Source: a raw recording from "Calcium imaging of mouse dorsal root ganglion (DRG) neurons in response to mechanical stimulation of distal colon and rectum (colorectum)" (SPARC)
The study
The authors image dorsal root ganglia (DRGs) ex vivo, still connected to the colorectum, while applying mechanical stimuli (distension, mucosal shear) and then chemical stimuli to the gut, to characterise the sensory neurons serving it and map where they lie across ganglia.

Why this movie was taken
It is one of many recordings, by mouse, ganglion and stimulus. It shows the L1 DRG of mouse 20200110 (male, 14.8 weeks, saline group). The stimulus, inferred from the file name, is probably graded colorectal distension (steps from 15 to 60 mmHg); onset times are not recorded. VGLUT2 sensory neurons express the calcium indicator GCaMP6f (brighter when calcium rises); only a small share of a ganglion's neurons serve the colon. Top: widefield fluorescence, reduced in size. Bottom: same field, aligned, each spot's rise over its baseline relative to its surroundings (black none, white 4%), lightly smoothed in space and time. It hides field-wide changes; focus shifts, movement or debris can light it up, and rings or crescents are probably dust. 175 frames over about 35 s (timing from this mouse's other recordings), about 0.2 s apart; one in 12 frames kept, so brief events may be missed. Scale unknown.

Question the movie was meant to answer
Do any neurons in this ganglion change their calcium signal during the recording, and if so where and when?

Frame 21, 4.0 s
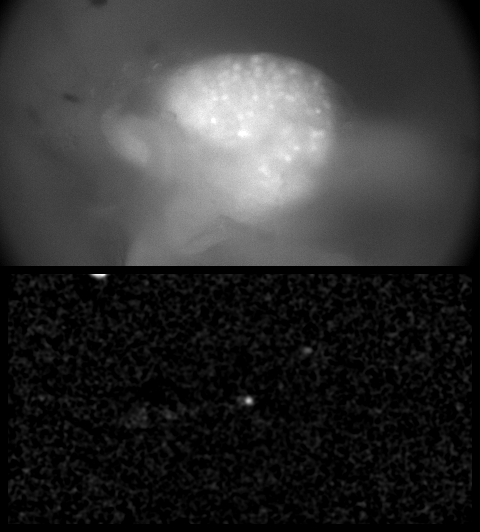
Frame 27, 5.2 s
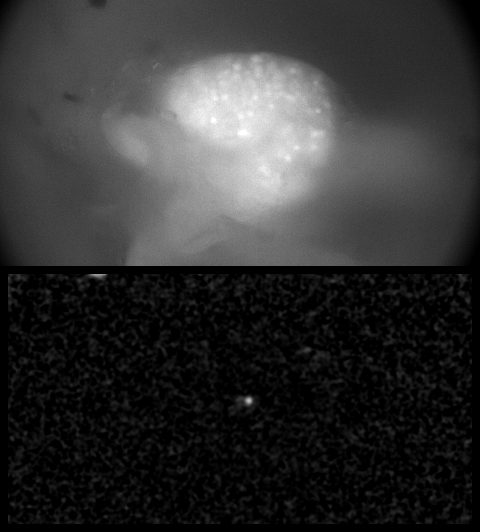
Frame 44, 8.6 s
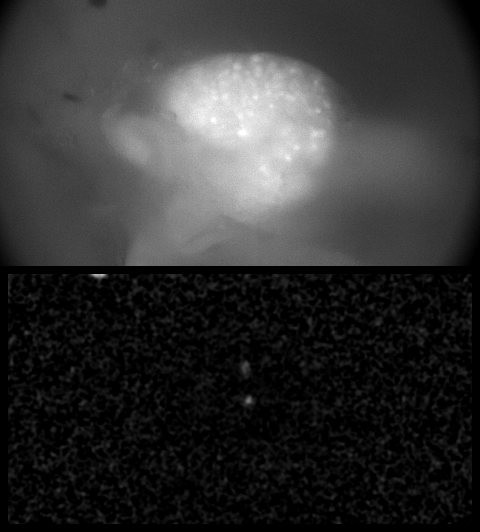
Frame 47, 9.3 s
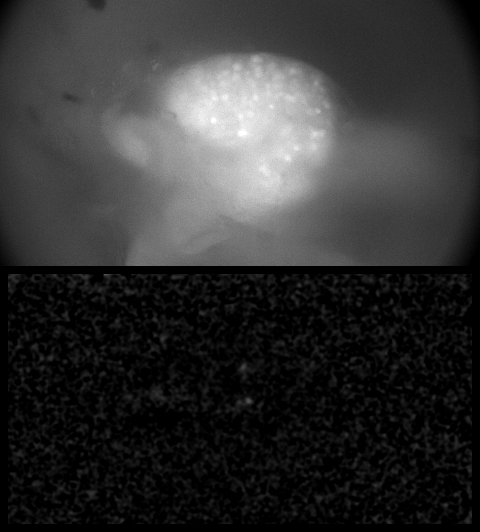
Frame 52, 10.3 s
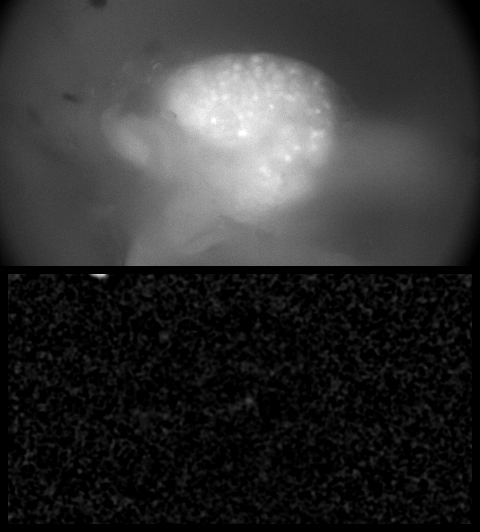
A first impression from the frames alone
Four out-and-back displacements act as an internal clock for the unrecorded stimulus. The tissue moves out near 4.0, 10.5, 17.1 and 23.5 s and back near 9.1, 15.5, 22.1 and 28.9 s, so each hold is about 5 s and each cycle about 6.5 s. The paired gain and loss is seen at 4.0, 9.3, 15.5-15.9 and 22.5 s and is clearest at 23.5 s. Four 5 s steps match the protocol cited in the notes. The fourth outward shift is the strongest, which would suit the largest pressure. If right, stimulus onset and relative load can be recovered from movement alone, here and in other recordings without timing logs. It also means that movement artefact is locked to the stimulus, so stimulus-locked brightness changes need particular caution.

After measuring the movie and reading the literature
Ganglion movement records when the gut was stretched
The whole ganglion shifts slightly four times, for about five seconds each, in all four gut-stretching recordings checked but neither of the two fluid-flow recordings, so unlogged stretch times can probably be read from the movement, although its size and direction do not reliably give the pressure.

Two tests that would decide the cause could not be run: there is no pressure log and no unstimulated recording. What follows is therefore seen movement plus an inferred cause.

The movement is real. The deposited stack had already been registered: blank rows come and go at the top edge and the vignette jumps by about a pixel, so tracking the ganglion alone hides part of the motion. Subtracting the vignette shift gives four mostly vertical plateaus. The ganglion moves out at about 4.2, 10.7, 17.1 and 23.7 s and back at about 8.9, 15.6, 22.1 and 28.7 s; the first step is weak. The whole ganglion moves; the lobe flashes are brief relative movements, up to 0.52 px at 23.5 s. A four-pulse template gives 5.0 s holds, R2 0.90, against at most 0.67 in 60 surrogates.

The rhythm appears in 4 of 4 distension or probable-distension movies, one of them (0623) only partly and with changing direction, and in 0 of 2 shear movies. Adding it artificially to the shear movie of the same ganglion was detected at 0.2-0.4 px. Against this, with step sign left free the two vertical shear traces fit slightly better than their surrogates, though poorly and at 0.14 px or less, and 0917 shows no staircase horizontally. Shear moves the tissue too, so it is the rhythm, not movement itself, that is informative.

Pull through the attached nerves by the published 5 s distension steps is the likeliest cause. Load is another matter: displacement grows at every step in only 1 of 4 movies, and even there the fourth outward jump is not larger than the third. Creep or slack in the nerves could explain this, untested.

Could processing have produced it? Keeping one frame in 12 cannot invent 25-frame holds from slow motion, though it can alias fast oscillation, as perhaps in the shear movie. Spatial reduction limits precision. Registration produces some single jumps, but not the first two outward steps, which precede any blank row. Seconds depend on an inferred frame rate.

Brightness locked to the steps is modest: 0.012% of ganglion pixels exceed |r| 0.5, and the strongest changing cell is not step-locked. Its rise begins near the registration jumps at 14.5 s, so its onset needs care.

The nearest paper opened, the source, reports this movement (up to 50 microns at 60 mmHg) and by its caption plots it in Fig. 3C, unseen here. What remains is a practical trick for re-using these files. I found no paper using it.

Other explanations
1. Stage, perfusion or another rhythm unrelated to the stimulus: about 0.05. Onset differs between movies (1.3-4.8 s) while hold and period agree, and neither shear movie shows it; not excluded without an unstimulated control.
2. Spontaneous colorectal contractions: about 0.02. Sharp edges, fixed holds and repetition across mice suggest a valve; nifedipine was in the bath in the earlier protocol.
3. Artefact of the registration already in the deposited file: about 0.03 for the whole pattern. It does create jumps at 14.6-15.5 and 28.2 s, but the first two outward steps precede any blank row and the pattern survives vignette correction.
4. Focus change: may contribute, not excluded. Sub-pixel translation is common to top, right, left and root regions.
5. Direct valve or shear effect: shear also moves tissue (0515 moves around 5-10 s; 0110 oscillates from about 11 to 28 s), so movement in itself is not specific to distension; the four-hold rhythm is what differs.

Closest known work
Nearest: PMC7991386 (source, opened in part). Same preparation and 5 s steps; reports and apparently plots distension-driven ganglion translation, as a nuisance to remove. Left as new: only the re-use of that movement to recover step times in files without a log, and the finding that amplitude order does not carry over.
PMC6513768 (opened, passages): earlier paper with the same four 5 s steps; says optical recording needs movement under a few microns and uses computer-controlled valves; no use of motion as timing in the passages read.
PMC9142688, PMC5559509, PMC6305597, PMC7318612 (openings only, not opened): motion correction in calcium imaging; no gut distension or recovery of stimulus timing in the openings.

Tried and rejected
Direct tracking of the deposited frames alone: hides part of the motion because the file is already registered. Blank-row count as the shift: too coarse in the main movie; vignette used instead. Corner-based correction for 0623 did not resolve steps 3-4; horizontal residual did. First coarse surrogate test covered only the main movie, and by it 0625 vertical (R2 0.67) did not exceed the main movie's surrogate maximum of 0.68; repeated per movie with a finer grid. Step-locked brightness in the ganglion: small but above other lags (99th percentile of |r| 0.30 at zero lag, 0.20-0.24 beyond a few frames; 0.012% of pixels above 0.5). The strongest changing cell (x229, y122) rises from about 14.5 s and is not step-locked (r -0.07); step-locked paired crescents look like fixed dust. Frame-change energy marks edges but is noisy in 0625. A sixth movie could not be opened.

